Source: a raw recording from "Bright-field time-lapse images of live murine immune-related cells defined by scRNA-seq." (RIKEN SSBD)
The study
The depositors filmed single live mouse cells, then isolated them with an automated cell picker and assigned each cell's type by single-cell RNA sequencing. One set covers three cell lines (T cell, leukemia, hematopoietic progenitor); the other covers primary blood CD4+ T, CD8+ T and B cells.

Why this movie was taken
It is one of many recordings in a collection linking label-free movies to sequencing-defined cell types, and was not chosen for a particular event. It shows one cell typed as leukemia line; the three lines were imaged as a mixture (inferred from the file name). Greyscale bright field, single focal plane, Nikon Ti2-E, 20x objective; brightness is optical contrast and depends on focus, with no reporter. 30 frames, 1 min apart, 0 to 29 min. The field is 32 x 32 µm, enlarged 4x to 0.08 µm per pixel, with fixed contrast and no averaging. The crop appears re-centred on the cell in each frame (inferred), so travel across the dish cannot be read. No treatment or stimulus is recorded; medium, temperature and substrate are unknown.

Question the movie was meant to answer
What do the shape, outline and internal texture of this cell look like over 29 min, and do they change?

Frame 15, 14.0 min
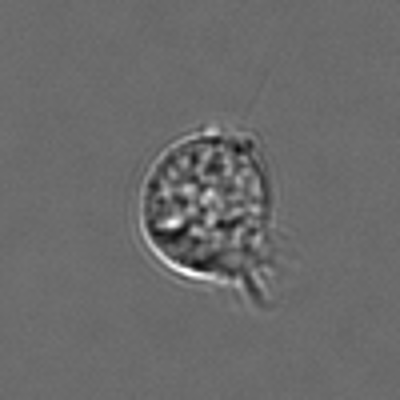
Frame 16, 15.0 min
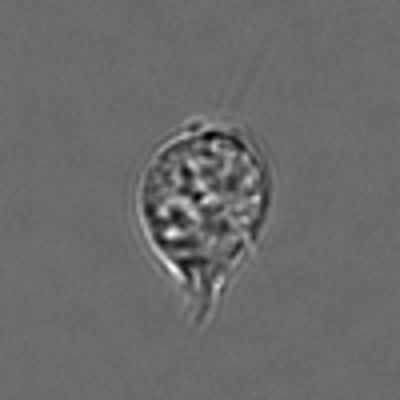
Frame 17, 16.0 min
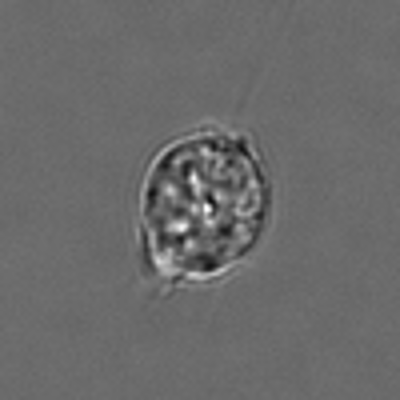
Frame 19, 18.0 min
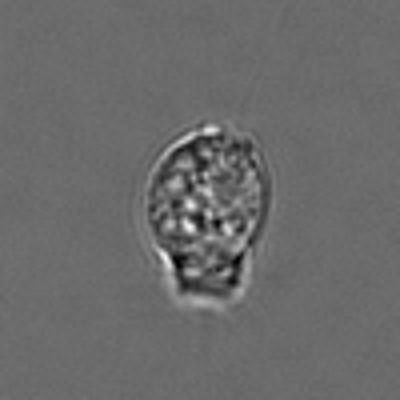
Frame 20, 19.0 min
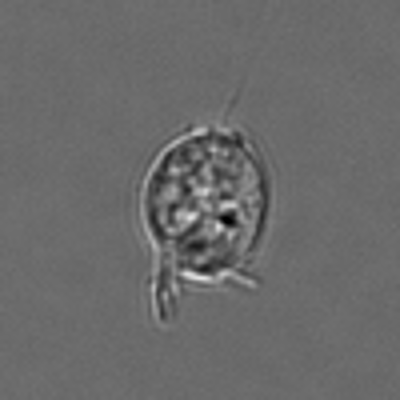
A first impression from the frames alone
Ruffling continues through a ten-minute stall, then travel restarts. Against the fixed background, the body advanced about 44 µm by 14 min, only about 3 µm from 14 to 24 min, then about 12 µm more. Skirts and lobes kept forming during the stall, including the large squared lobe at 18 min, so visible protrusion does not predict travel. The stall began as ruffling first switched to the corner beside the shoulder knob, and travel resumed when the cell filled and then ruffled at that corner. Inference: either the sheets failed to grip the dish or the rear held the cell back.

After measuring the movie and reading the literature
Crawling leukaemia cell pauses ten minutes while ruffling
Tracked against faint fixed texture around it, a crawling mouse leukaemia cell covered about 44 µm in 14 minutes, ended only 3 µm further on after the next ten while still pushing out membrane sheets, then moved on; 2 of 4 leukaemia cells filmed showed such a pause, and its cause is untested.

A mouse leukaemia cell crawls with a ruffling front at its lower end and a thin fibre trailing behind. The depositors' crop follows it, so it seems to stay put. The faint texture around it registers sharply from frame to frame, and 181 frame pairs agree to about 0.05 µm.

In that frame the cell advanced 43.7 µm in 14 min, 3.0 µm from 14 to 24 min, and 12.2 µm in the last 5 min. The reader's numbers are right. Shuffled steps give so small a ten-minute displacement in 0.2% of orders. The movie was not averaged or projected, and re-centring cannot create the stall because travel is read against the background. Whether that texture belongs to the dish or the camera is unresolved; if it is the camera, stage drift would be uncounted.

Two details need correcting. The stall contains a 4.6 µm advance at 17-19 min and a 3.1 µm back-slide at 21-24 min, and the squared lobe at 18 min belongs to the advance. The front also pointed to the lower-right corner at 22 min, when the cell slid back, so turning to that corner does not reliably restart travel.

Does protrusion predict travel? Protruding area does not (rho 0.08). Front activity in the resting part of the stall equals that after restart (2.30 and 2.31), with little movement in one and 2.4 µm/min in the other. Against this, activity was higher in the run (3.40), lower at 20-24 min (about 1.9), and rises weakly with speed (rho 0.42, p = 0.02). Front direction is no better than always guessing straight down.

A similar pause with sheets occurs in plate1_73: 2.6 µm net in ten minutes between runs of 23.9 and 16.3 µm. That makes 2 of 4 leukaemia cells. A round T cell without sheets has equally slow stretches, so slowness alone is not special.

The best explanation is ordinary stop-and-go crawling. The cause of the pause is untested: slipping sheets, a rear that holds, or weaker protrusion. All five back-steps lie within about 30° of the rear fibre, but the fibre was there in the fast run too.

The record reports none of this, and no paper was found. The nearest opened paper describes neutrophils that slow with an active front, turn and run (PMC9225946); T cells also pause spontaneously (PMC5747518). Only the setting is new. Contact imaging through a pause, with faster frames, would separate grip from leash.

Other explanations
Separate explanations of the stall:
(1) Rear fibre as a leash that sets the pause (about 10%). For: all five back-steps (8-9, 16-17, 21-24 min) point within about 30° of the fibre; no chance test was run. Against: the fibre was equally present in the fast run (up to 8 µm/min) and at restart; the cell's own axis lies the same way; four other stall steps go forward-right or sideways.
(2) Local obstacle or substrate patch (about 6%). For: the stall is at one place. Against: none visible; not testable.
(3) Passive drift or partial detachment (about 5%). For: a round T cell with no sheets shifts 32 µm. Against: this cell has a front, a rear fibre and runs mostly towards its front.
(4) Stage, crop or registration error (about 4%). For: the background might be camera or optics pattern, which would leave stage drift uncounted. Against: strong closure and agreement of crop and centroid tracks; fibre lines fit the background frame better than shuffles.
Mechanisms inside ordinary crawling, not separable here: sheets failing to grip (sheets form and vanish while the body stays, a check, but no contact imaging), and weaker protrusion (activity 3.40 in the run, 2.52 in the stall, but 2.31 at restart).

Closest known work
Nearest: PMC9225946, passages read. Zebrafish neutrophils decelerate and turn with active front actin, then run, with similar search phases before any gradient. Same: slow phase with an active front, then a run. Differs: cell type, living tissue, gradient, actin reporter. Left as new: only the setting (a mouse leukaemia line in a dish, label-free).
PMC5747518, passages read: spontaneous T-cell pauses without cell contact, linked to Orai1 calcium signals. Same: spontaneous stop-and-go. Differs: T cells, microchannels and lymph nodes, calcium measured.
PMC2928276, passages read: T cells after CD3 stimulation ruffle from several sites and migrate poorly. Same: ruffling without travel. Differs: induced, and polarity is lost.
PMC3808352, passages read: neutrophils with normal pseudopods but poor tail retraction translocate poorly. Same: protrusion uncoupled from travel by the rear. Differs: mutant cells with long tails.
PMC3817791, passages read: lamellipodia background only. PMC7010256, opened, no passage matched. A paper recalled as linking ruffles to poor adhesion was searched for and not found, so it is not used.

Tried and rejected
Crop position as travel: useless, the crop is re-centred.
Front direction as a predictor: no better than a constant guess.
Shape change against step in all six movies: rho 0.73, 0.65, 0.42, -0.12, 0.01, 0.29 in order main, plate1_73, plate12_60, plate15_57, plate14_41, plate3_29; clear in 3 of 6, and not background-subtracted.
Fixed spot in plate15_57: within 1 px in the background frame for 6 frames, later out of view. It also helped the registration and could be dust in the optics, so it is partial support.
Fibre pivot: background frame median miss 0.59 µm against 1.26 at the 1st percentile of shuffles. But the crop frame gives 0.37, as lines leaving one point on the cell would, and pivots from 4-13 and 14-28 min differ by about 7 µm. Weak support; angles at 0-3, 26 and 29 min were left out.
Camera or dish pattern: mosaics matched across movies at 0.31-0.45 with no positive control, and near-integer shifts fit both. Unresolved.
First fits of plate12_60 and plate3_29 had large residuals; refitted, plate3_29 still had gaps. No discrete neighbour in the main movie to use as control.

